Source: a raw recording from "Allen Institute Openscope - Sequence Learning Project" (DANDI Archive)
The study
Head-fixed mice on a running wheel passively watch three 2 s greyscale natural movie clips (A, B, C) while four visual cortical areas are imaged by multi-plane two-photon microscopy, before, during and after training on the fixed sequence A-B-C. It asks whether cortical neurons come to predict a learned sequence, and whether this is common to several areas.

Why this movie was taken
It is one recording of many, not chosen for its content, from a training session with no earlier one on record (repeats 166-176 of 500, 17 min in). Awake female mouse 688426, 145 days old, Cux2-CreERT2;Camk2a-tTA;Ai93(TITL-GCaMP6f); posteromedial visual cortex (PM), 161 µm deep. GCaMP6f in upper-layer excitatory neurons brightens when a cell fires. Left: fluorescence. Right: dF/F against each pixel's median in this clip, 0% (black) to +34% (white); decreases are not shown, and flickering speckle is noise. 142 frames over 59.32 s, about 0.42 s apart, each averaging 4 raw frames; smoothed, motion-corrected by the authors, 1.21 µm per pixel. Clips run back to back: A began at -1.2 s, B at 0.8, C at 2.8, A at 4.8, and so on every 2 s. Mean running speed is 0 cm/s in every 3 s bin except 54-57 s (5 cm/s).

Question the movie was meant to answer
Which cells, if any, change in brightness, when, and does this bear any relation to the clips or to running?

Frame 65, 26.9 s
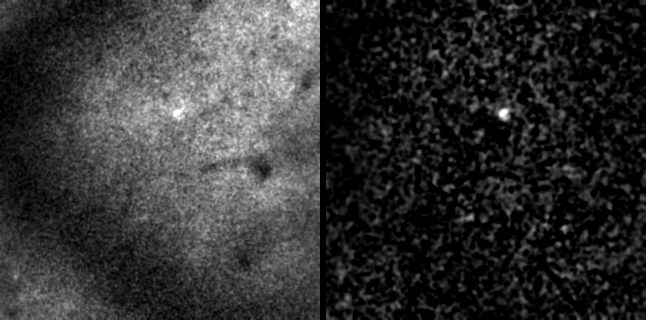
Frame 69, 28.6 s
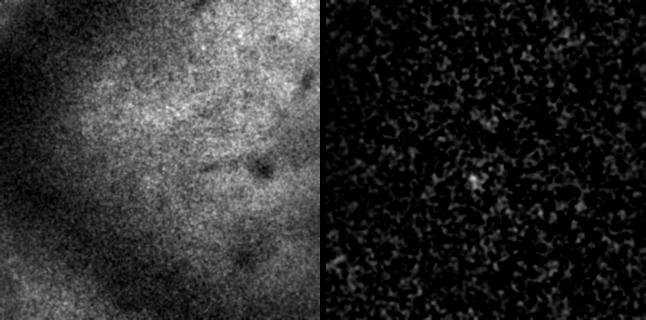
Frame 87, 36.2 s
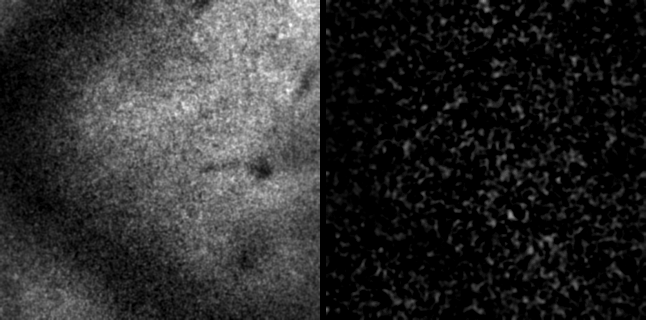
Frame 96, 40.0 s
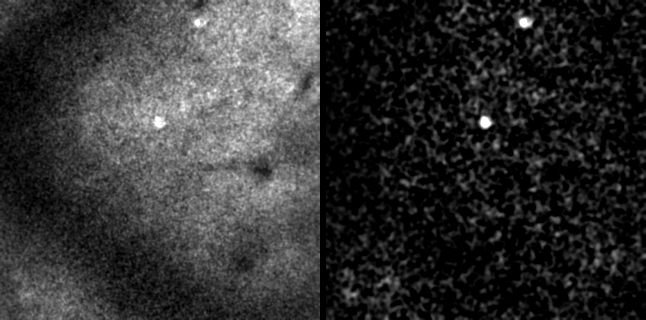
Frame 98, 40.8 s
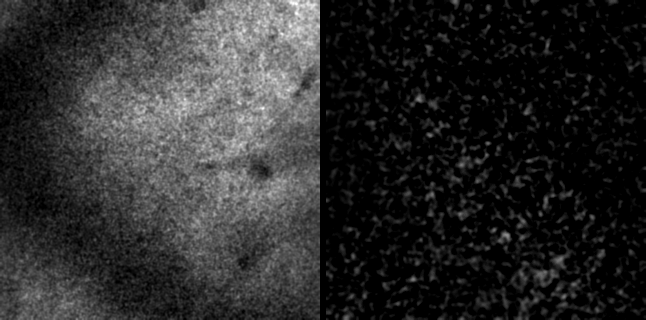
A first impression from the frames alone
The end-of-B neuron responds in a minority of fixed-order repeats, although its site responded in most random-order repeats before training. Seen: the soma is clearly bright at the B-to-C change at 26.9, 50.9 and 56.8 s and weakly at 32.8 s, and shows nothing at 38.7 s. Other transitions yielded no noted response, giving about three or four of ten. From the notes: four days earlier, in random order, a soma at this place lit at the end of seven of eight Bs. Inference: the response may have become less reliable once what follows B is fixed, as in expectation suppression or adaptation. This would be a change in strength rather than anticipation. Focus, cell matching, arousal and very few repeats are serious alternatives.

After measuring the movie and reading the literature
End-of-clip neuron: smaller responses, reliability change unproven
One mouse visual-cortex neuron that fires as clip B ends answered 6 of 10 repeats in fixed order against 7 of 8 in random order four days earlier; its responses were probably smaller, but a loss of reliability is not shown, and a different focal plane, which clip came before, or chance could explain the change.

A neuron in posteromedial visual cortex brightens briefly as clip B ends. The first reader saw it in three or four of ten fixed-order repeats, recalled seven of eight in random order, and suggested that learning what follows B had made it less reliable.

The tests that would decide this could not be run: all 500 repeats, the random block on the same day, and B trials matched for the clip before. What follows concerns one cell in three one-minute excerpts.

The response is real. B-to-C peaks reach 28.9%, while the other transitions stay below 5%. The reader's count was low: a 15.4% response at 45.0 s and an 11.6% one at 2.9 s were missed, and 38.7 s is weak, not empty. Six of ten pass threshold. Seven of eight in random order is correct. These proportions do not differ (p=0.31), but power is only 15%, so equality is not shown either.

The size of the response probably did fall. Mean peak is 14.3 against 24.0% (p about 0.05). The movie's display ceiling cuts most of the strong random-order responses, so the real gap is probably larger; with a common ceiling p is 0.027, with mostly unsaturated pixels 0.043-0.068. Summed over the window, however, p is 0.15-0.32. Averaging four raw frames can also cut a brief peak by up to 39% depending on its phase.

The next training day also gives six of ten, so fixed order totals 12 of 20, the direction the reader expected. Its mean size lies between the other two sessions and differs from neither (p=0.20 and 0.41), so neither persistence nor recovery is shown.

The cause is untested. In random order the cell answered B with C, A, B or grey next, so it signals late B or its offset, not C. The C-linked neighbour, 24 µm away, doubled on day 1 and fell to 8.8% on day 2; such opposite changes suit a shifted focal plane or cell-specific drift. Local images match imperfectly between days (0.71), but footprint differences overlap within error. In random order, B after grey averaged 29.5% (n=5) and after a clip 14.8% (n=3), like training, where B always follows A; p=0.07, suggestive only. A field-wide check was inconclusive.

V1 responses to natural movies that keep their timing but vary in strength between sessions are known (PMC8397750; PMC8397766), as are sparser codes after sequence training (PMC10849505). No paper on this dataset was found.

Conclusion: a lasting end-of-B response, probably smaller on the first fixed-order day; lower reliability is unproven, and learned expectation as the cause stands at about 8%.

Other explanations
Preceding clip (adaptation), 15-25% as a contributor, may coexist. In random order, B after grey (n=5) averaged 29.5%, B after a clip (n=3: 1.6, 27.2, 15.7) 14.8%, like day 1 (14.3), where B always follows A. Against: p=0.07; the strong values are at the ceiling; a field-wide test was inconclusive; day 2 reaches 40% with A always before.
Learned expectation, about 8%. For: smaller peaks, 12 of 20 over two fixed-order days. Against: day-1 peaks rose rather than fell within the clip (9.9 then 18.7%, p=0.15), though 166 repeats had already passed; the neighbour rose. Predictable B, A-before-B and C-after-B cannot be separated here.
Wrong cell, about 10%: spacing and clip preference of the pair match in the random session; day 2 is nominally 12 µm deeper and less sure.
Arousal or running: the largest response falls in the only running bin (54-57 s), but 22.8-23.5% occurs without running. Pupil unavailable.
Fading or focus loss within the movie: excluded by the C soma (9 of 10 trials at 34.8% or more) and the 0.98 correlation.

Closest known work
Nearest: PMC8397750 (Xia 2021, passages opened): V1 neurons answer a natural movie in brief episodes, stable in time, unstable in gain across weeks. Same: fixed moment, variable size. Differs: V1, weeks, many cells, no order training. What is left as new is only one PM cell in a random-to-fixed-order comparison, cause unknown.
PMC8397766 (passages opened): bidirectional changes of natural-movie response events across sessions, with screening for z misalignment; V1, no sequence learning.
PMC10849505 (passages opened): V1 ABCD training, sparser responses afterwards, smaller share of cells per element; cells not tracked across days.
PMC9981605 (passages opened): higher gain for unexpected gratings in V1, adaptation and expectation modelled together.
PMC12803279: seen as search opening only, not opened.

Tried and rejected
Lateral drift, bleaching and within-movie focus change: rejected. ROI radius 4-6 px: 5-6 of 10. Summed instead of peak response: p=0.15-0.32. Display ceiling: real, raises rather than removes the size drop; it invalidates comparing maxima (40% day 2, ceiling 49%; 32% random, ceiling 34%) and the uncapped random-v-day-2 p=0.90, both of which I had leaned on. Sampling phase: averaging four raw frames (0.42 s) can lower the peak of a brief modelled transient to 0.61 of its best value, so single-trial sizes and some threshold failures could come from averaging; it does not explain near-zero trials. Footprint change as focus evidence: downgraded. Circular shifts: 0 of 135 match the locking in random order; 8 and 2 of 135 in the 6 s periodic movies. Field-wide grey-before effect: inconclusive, B 5.9-9.3 after grey v 6.1-6.8 after a clip.

